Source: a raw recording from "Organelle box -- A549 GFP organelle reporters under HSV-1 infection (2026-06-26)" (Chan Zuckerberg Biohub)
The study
Live A549 human lung adenocarcinoma cells, each well carrying one GFP-tagged organelle marker, are left uninfected or given mCherry-tagged herpes simplex virus 1 (HSV-1) at MOI 3 and imaged by spinning-disk confocal.

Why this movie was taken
It is one of 32 infected fields (wells B3, C3) with this marker, alongside 9 uninfected fields (well A3), collected to record organelles with and without infection. It was not chosen for what it shows and may be uneventful. Top left: GFP-tagged SLC3A2, a plasma membrane marker (maximum projection, which may miss part of the cells' depth). Top right: label-free phase reconstructed from brightfield, one plane. Bottom left: the virus's mCherry, which fills infected cells, one plane. Bottom right: Hoechst (DNA), one plane. Seven frames, every 3 h from 0 to 18 h after virus was added; 0.352 µm per pixel. Cells can move, divide or detach unseen between frames. Fluorescence is shown with gamma 0.7 and fixed contrast; bright parts can saturate. Bleaching, drift and focus are uncorrected. Fields of one well may overlap and are not independent replicates.

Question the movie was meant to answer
What, if anything, changes in the plasma membrane marker, cell shape, viral mCherry signal and DNA stain over 18 h after virus is added, and when?

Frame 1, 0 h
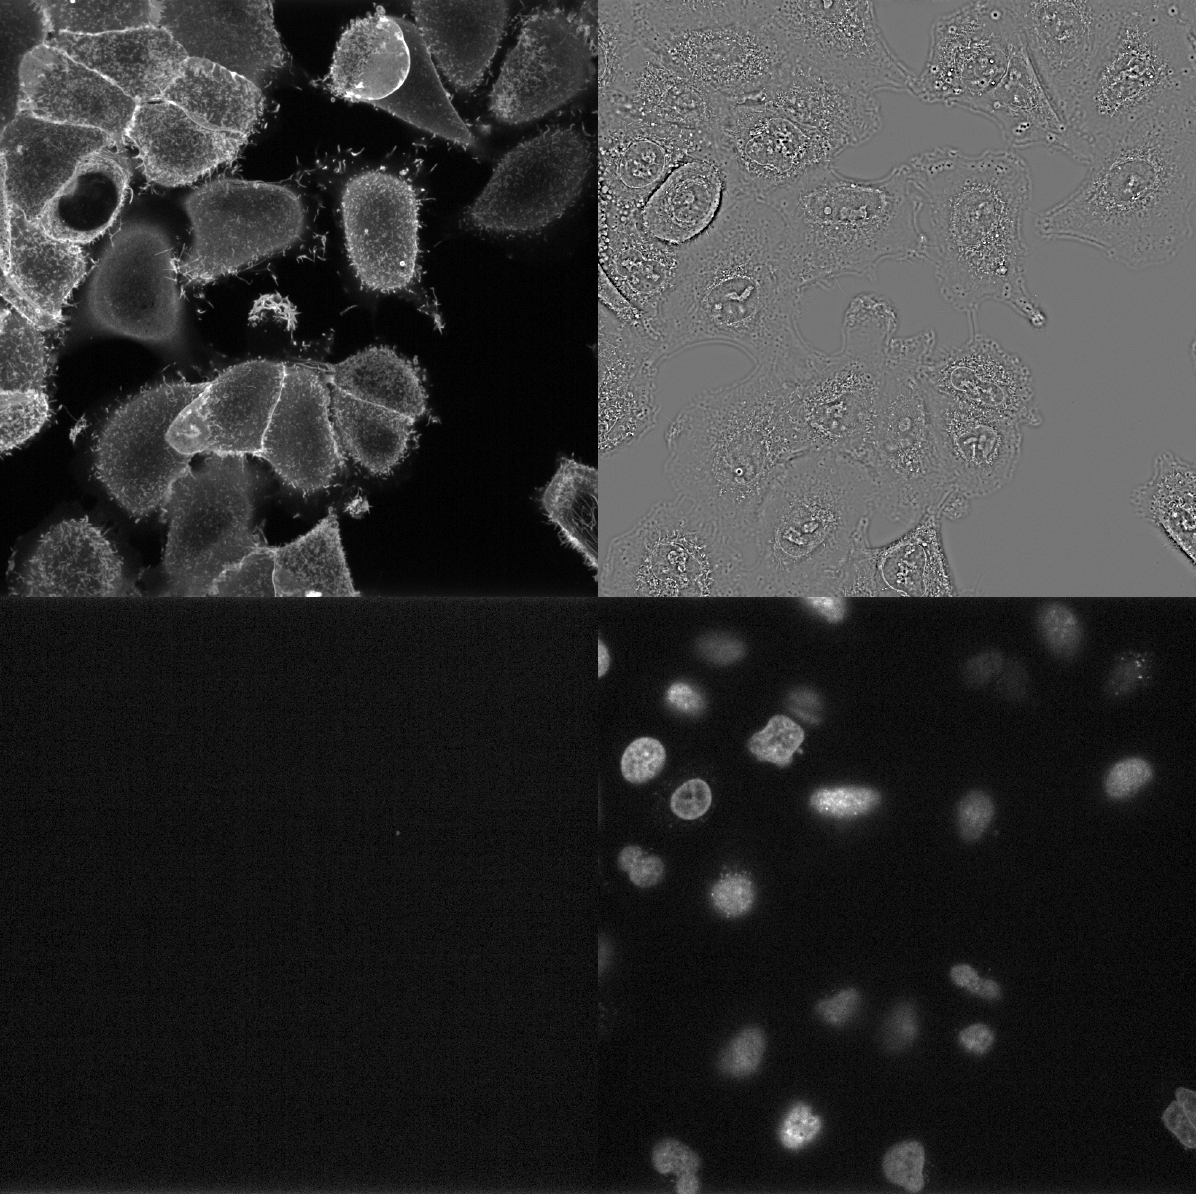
These A549 cells, a lung epithelial tumour line, grow as flat islands and loners. SLC3A2 (CD98hc) is a single-pass glycoprotein that carries amino-acid transporters such as LAT1 and xCT to the cell surface and binds β1 integrins, so its GFP tag traces the plasma membrane. Here it lights cell–cell contacts, where two membranes lie side by side, and short microvillus- or filopodium-like projections. Cells look wider in phase than in SLC3A2, so the projection probably misses some thin lamellae near the glass.

The experiment asks how HSV-1 remodels this surface. From other work, the virus fuses with the membrane or an endosome, sends its DNA into the nucleus, and expresses genes in waves while suppressing host synthesis. At a nominal MOI of 3, about 95% of cells should receive infectious virus, though the effective dose may be lower.

At this starting point no cell shows mCherry above background, as expected before viral genes are expressed. Most cells are spread and attached, with oval or lobed nuclei and textured chromatin. A few already differ: one raised cell at an island edge has an SLC3A2-free centre matching its nucleus, and another carries a bright, rounded dome. These predate any viral effect, so later rounding cannot automatically be blamed on infection.

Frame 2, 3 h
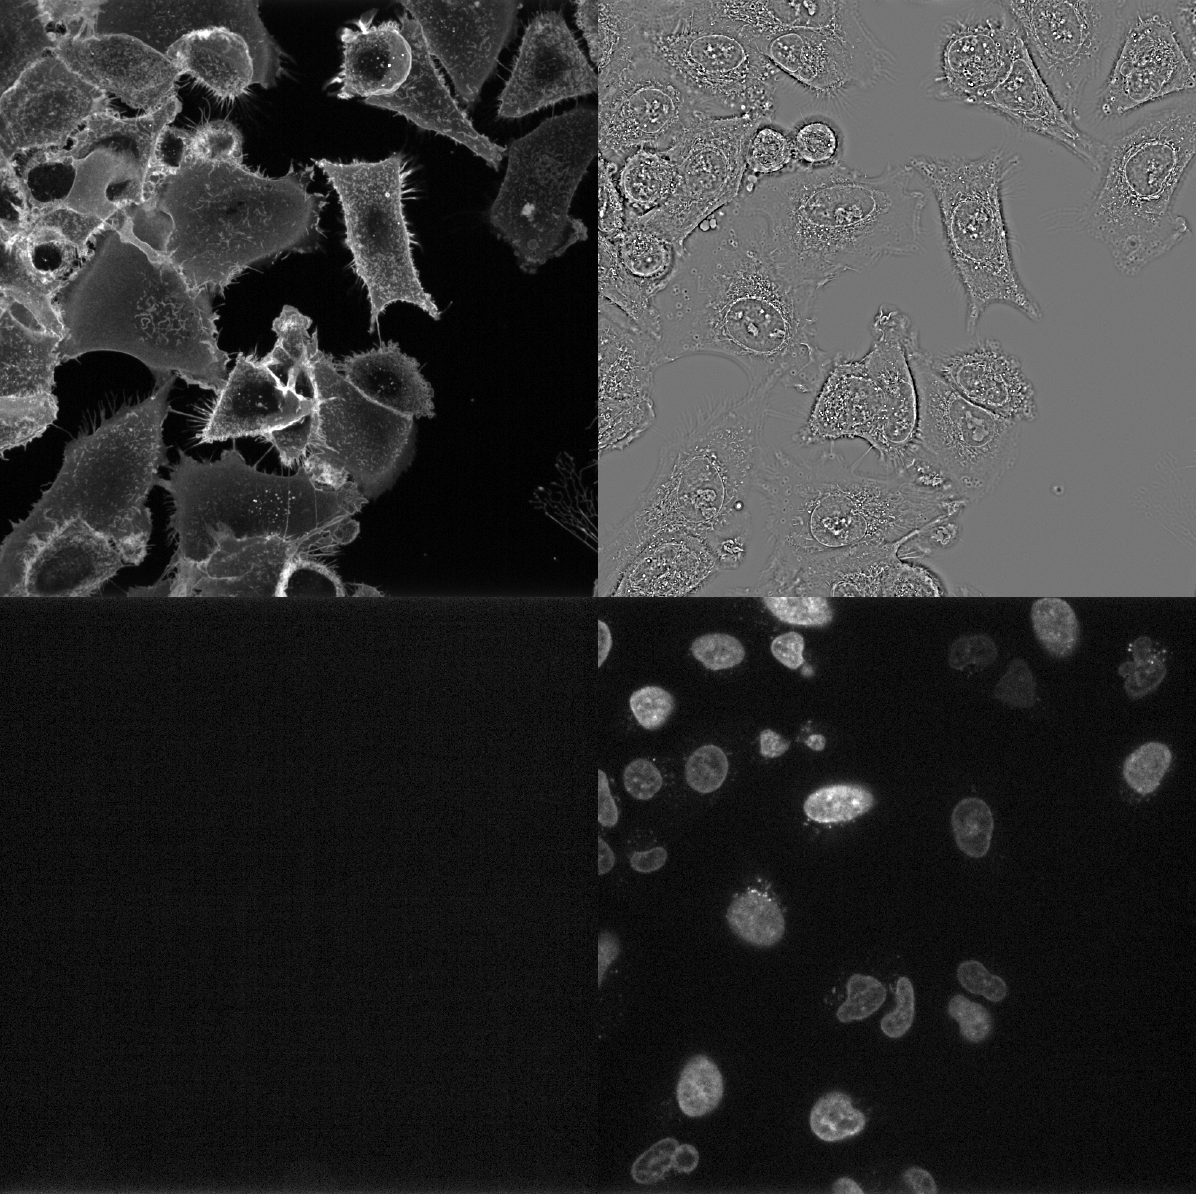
Several cells loosen their contacts and pull in their edges, while viral mCherry is only just above background in two cells at the field's lower edge. In the central island, the left cell separates while two middle cells draw together, folding their SLC3A2-lined contact into bright ridges; concave borders with fine spikes suggest actomyosin contraction leaving retraction fibres. The isolated cell loses its broad skirt in phase, so its narrowing is real. The apparent widening of flatter cells is mostly the projection now capturing lamellae that phase already showed. At the field edge, a cell has gone, leaving SLC3A2-bearing fibres; it probably crawled away or detached.

In the crowded island, SLC3A2-free centres overlie nuclei in more raised cells. Two small round cells now sit where one large lobed nucleus lay, either new daughters or dying cells. Nuclei look crisper and more rimmed, clearest in one of the two reporter-bearing cells. Focus contributes, but three uninfected fields show no such shift over these 3 h, so early chromatin change is possible.

Those uninfected fields also round cells for division, yet their SLC3A2-covered area grows by 6 to 21% while this field's stays near 65%. That favours infection over ordinary motility as the reason spreading stalls, though inoculum handling and well differences remain possible.

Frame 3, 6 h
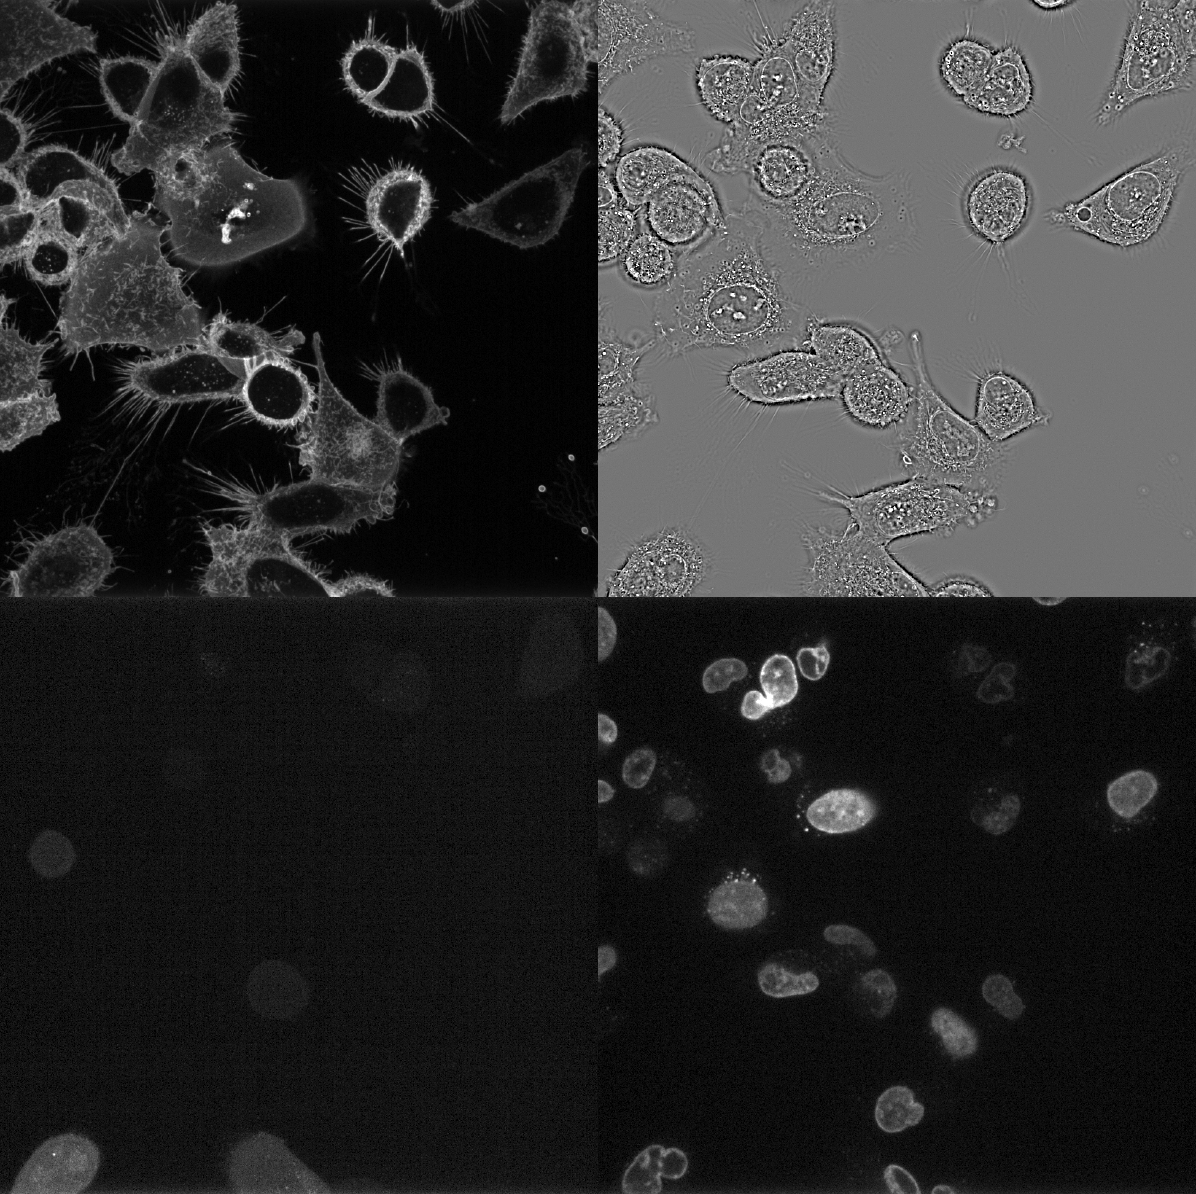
Viral gene expression becomes plain, while most cells contract. The two lower-edge cells, barely above background at 3 h, now carry clear mCherry. It also appears faintly in a round cell of the crowded island, one of the central island and one upper-island cell, in both members of the upper pair, in a cell near the upper field edge and in one small round cell. The uneven onset probably reflects differences in virus dose and cell state.

The lower pair's and several upper-island nuclei show Hoechst-rich rims around darker interiors, consistent with viral replication compartments pushing host chromatin outward, though a single plane cannot prove this.

SLC3A2-covered area falls from 65% to 42% of the field, while three uninfected fields spread to 81 to 85%, so this collapse belongs with infection. Rounding is not tied to reporter level: the isolated cell becomes compact without clear mCherry, while the brighter lower pair stays partly spread. Long SLC3A2-bearing fibres mark former footprints, so bodies retract faster than adhesions release. Dark centres are probably tops above the captured depth, not membrane loss.

Two broad cells stay flat and mCherry-negative. The upper one gains a bright SLC3A2 clump over its nucleus just as the faintly positive small round cell, with its lobed nucleus, presses on its edge: internalised membrane or an altered contact. The second small round cell is no longer identifiable.

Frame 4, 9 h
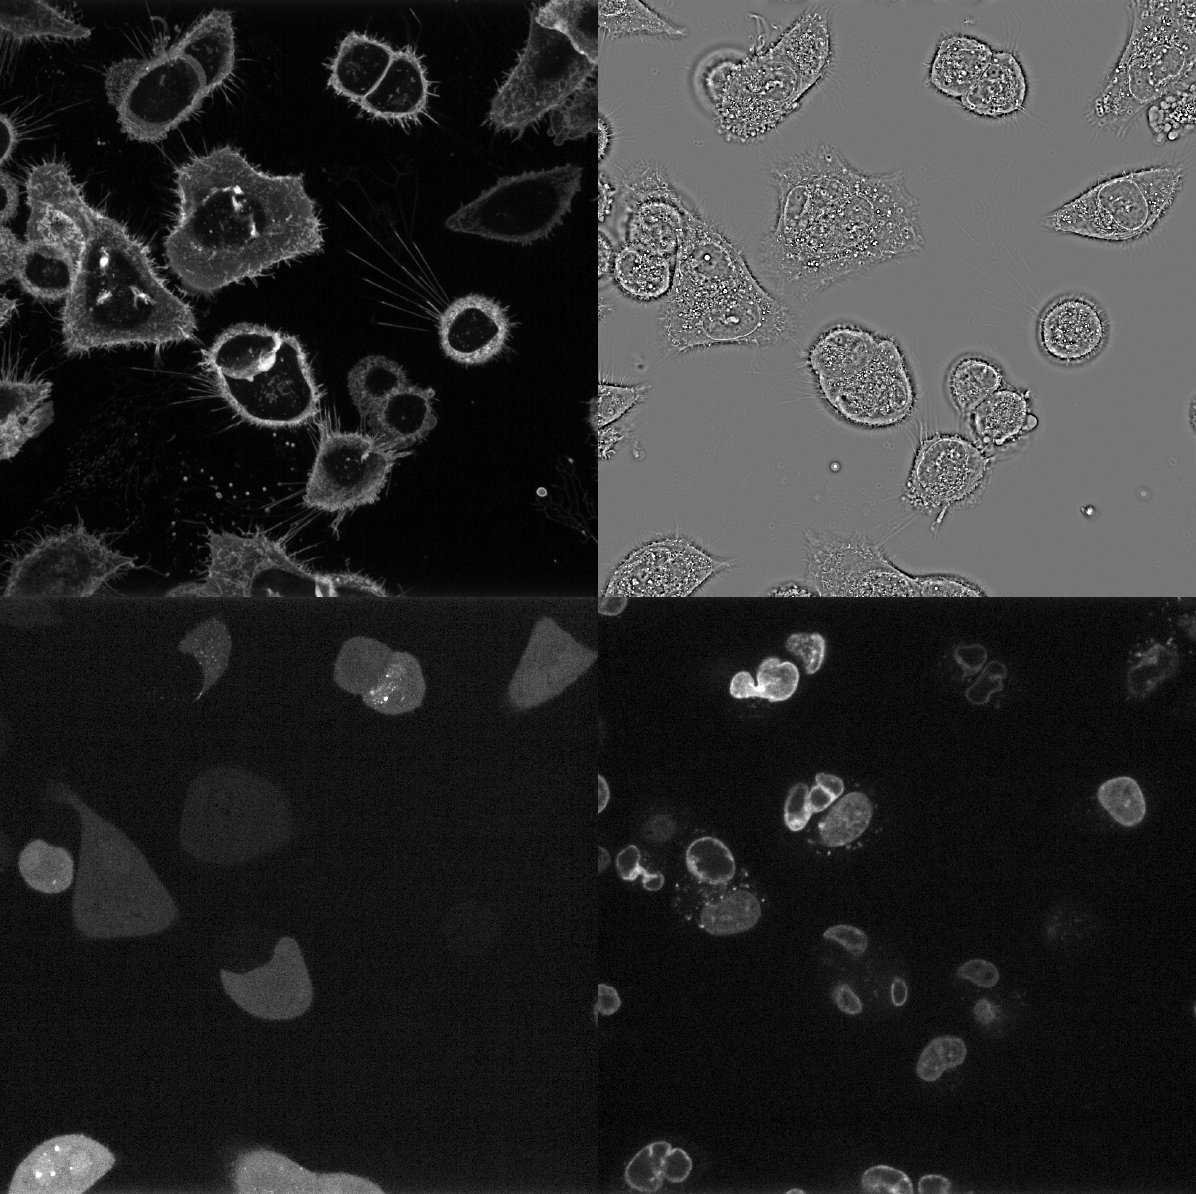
Viral gene expression spreads, and several infected cells now appear to fuse. mCherry brightens in the earlier positives and appears in others, including both broad flat cells.

In the central island, the elongated cell and its round neighbour have lost the SLC3A2-lined contact between them. One continuous, even mCherry body now holds two nuclei and curves around a third cell, still dim and walled off by an SLC3A2 ridge. The upper broad cell shows a similar union: the mCherry-positive small round cell at its edge is gone, a cluster of small rimmed nuclear profiles lies beside the large textured nucleus, and even, faint mCherry fills the cell. An infected cell has probably fused with this reporter-negative one. The lower broad cell gains one rimmed nucleus too. Both hold bright internal SLC3A2 clumps, perhaps remnants of contacts. In HSV-1 infection, gB, gD and gH/gL can drive such fusion, although it is usually rare with wild-type virus [PMC5962101]. Overlap or engulfment remains possible, especially for the lower broad cell. The upper pair keeps its partition and unequal mCherry, so fusion is not general.

More nuclei show rimmed Hoechst, fitting expanding replication compartments; uninfected nuclei stay unrimmed. The isolated cell shifts and rounds, trailing retraction fibres, with mCherry barely detectable.

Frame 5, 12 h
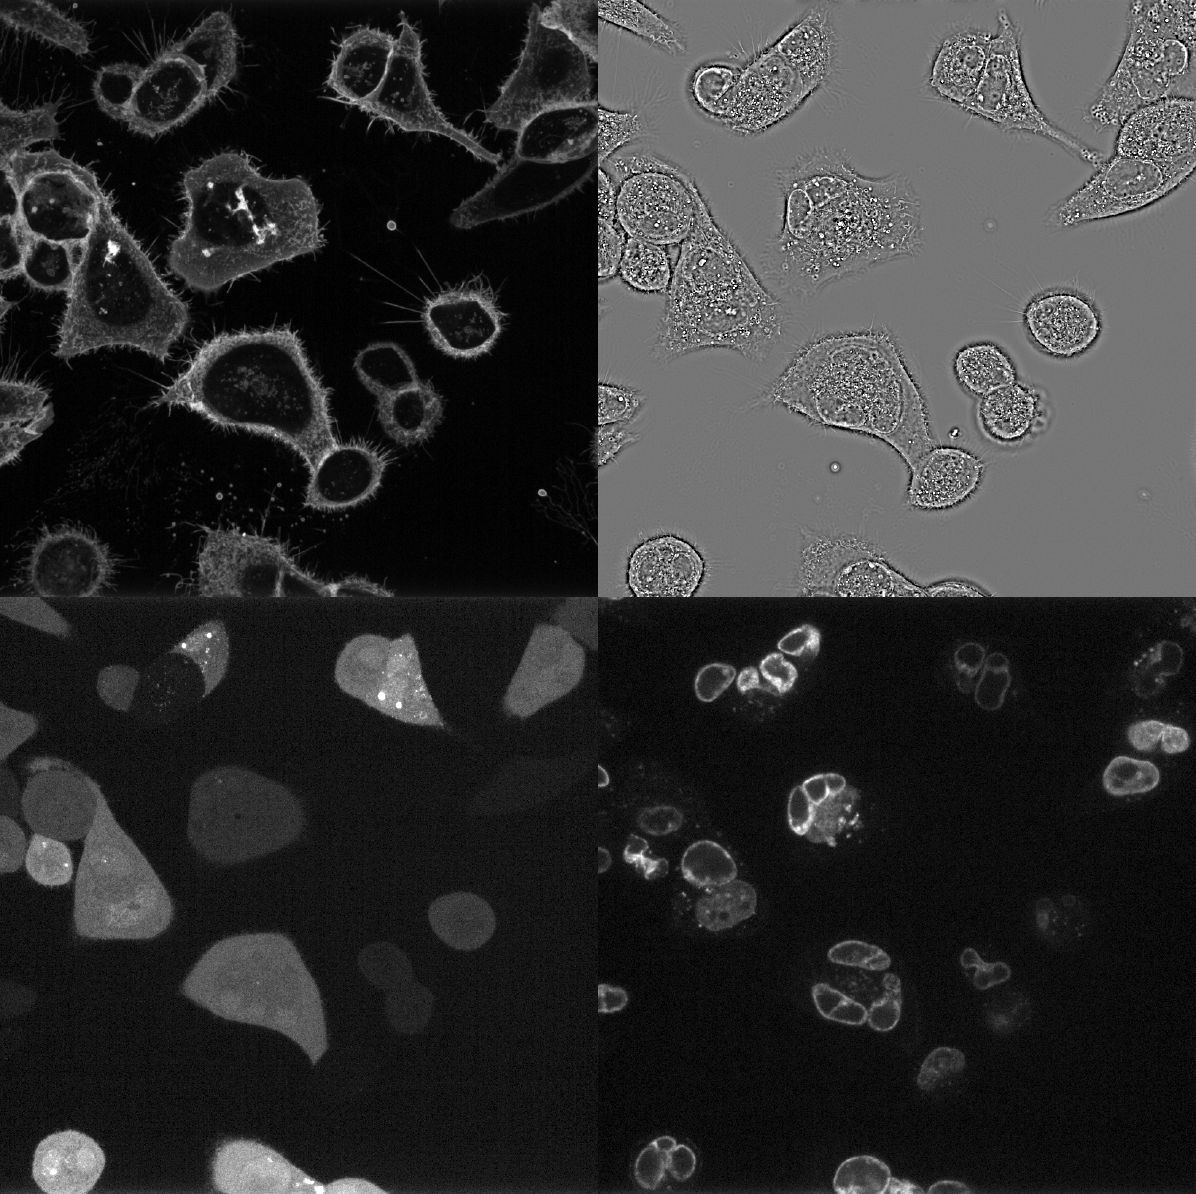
Fusion takes in the last partner in the central island. The dim third cell has lost the SLC3A2 ridge that walled it off at 9 h, and evenly bright mCherry now fills one body with at least three rimmed nuclei arranged in a ring. Losing the partition and a roughly fourfold mCherry difference together supports cytoplasmic mixing over overlap. The syncytium spreads again and touches the cell below, which stays behind its own membrane with mCherry barely above background. The upper pair keeps its partition even though both cells express the reporter; the right one extends a long process, so infection doesn't force permanent rounding.

The isolated cell is now clearly mCherry-positive, making infection a likelier cause of its 6 h collapse, though not proof. mCherry also appears faintly in the small paired cells and a spread cell near the field edge, and the lower-left cell rounds up. In the lower broad cell, both nuclei now exceed the cytoplasm in mCherry. mCherry puncta enlarge in several cells, perhaps as aggregates or lysosomes.

In the upper broad cell, the internal SLC3A2 forms a branched mass beside clustered, rimmed nuclei, fitting remnants of former contacts. More nuclei show cleared interiors, consistent with replication compartments still expanding.

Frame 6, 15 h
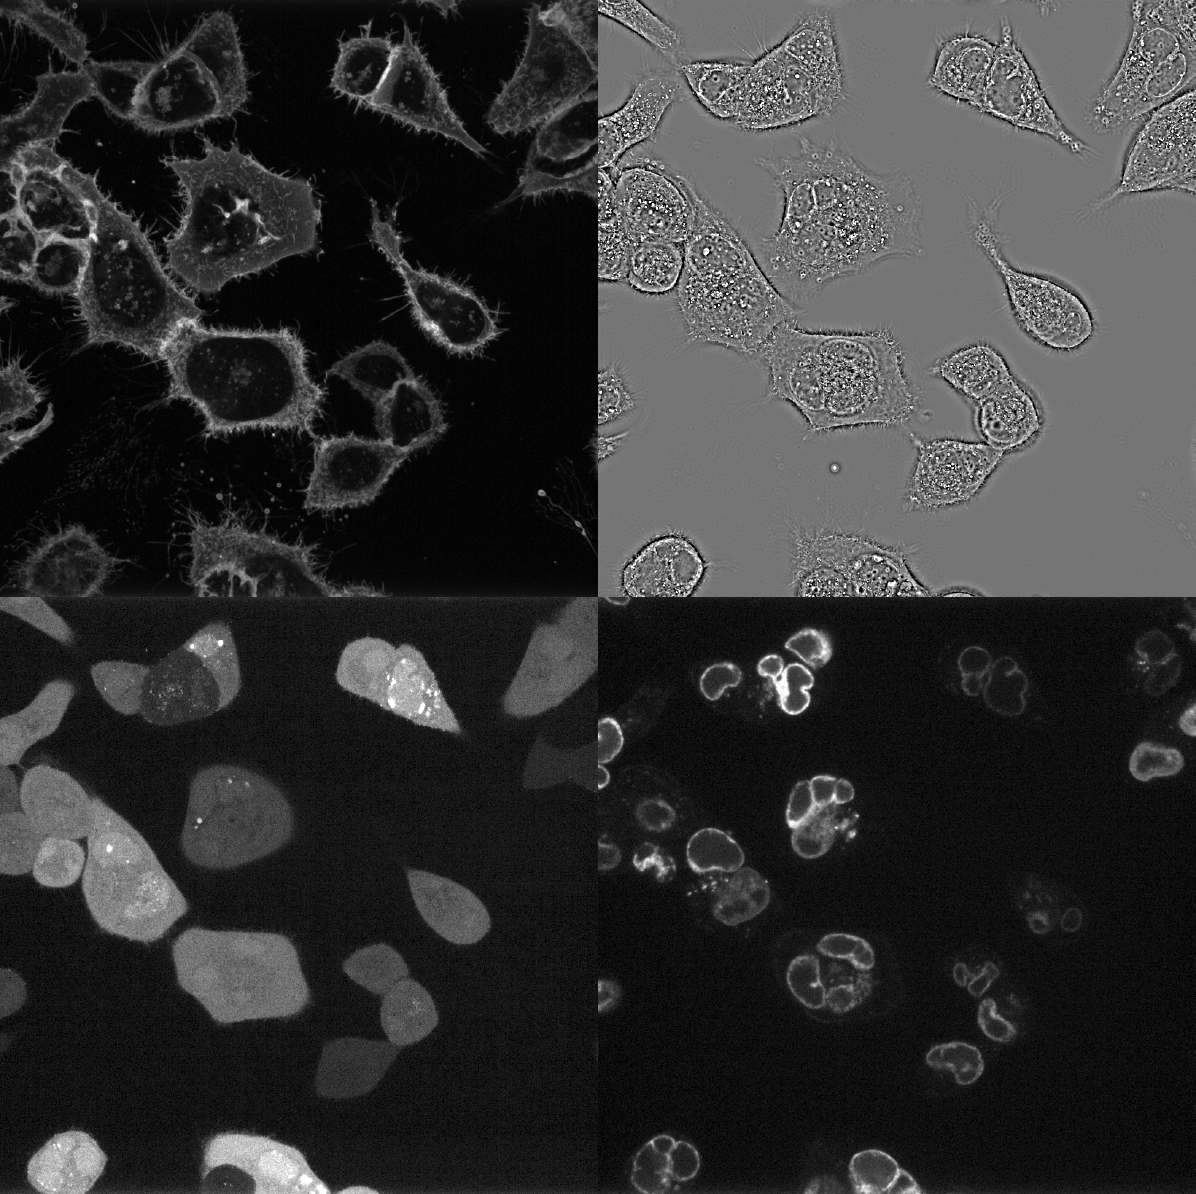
Infection advances in the late cells, while several that had rounded spread again. The cell below the syncytium, barely above background at 12 h, turns clearly mCherry-positive, and its textured nucleus gains a Hoechst rim around a cleared interior. It stays dimmer behind its own membrane, so this looks like its own gene expression, not fusion: either slow primary infection or virus passed on from a neighbour. The small pair also brightens.

The isolated cell brightens as it stretches into a teardrop with a long tail, so its collapse was reversible. In other work, HSV-1's US3 kinase remodels actin and promotes membrane protrusions [PMC13431605], but ordinary motility could suffice. The syncytium withdraws its tail and abuts the lower broad cell, with SLC3A2 concentrated where they meet.

SLC3A2 itself weakens: it dims in the flat margins of both broad cells, where projection depth matters little. Fusion remains selective: the upper pair keeps a brighter SLC3A2 partition, while mCherry puncta multiply in its right cell. The lower broad cell's SLC3A2 clump is now mostly scattered puncta, probably from breakdown or endocytic dispersal; the upper one's branched mass persists, dimmer. At the lower edge, an mCherry-poor region, perhaps a separate cell, indents a bright cell beside SLC3A2-rich folds.

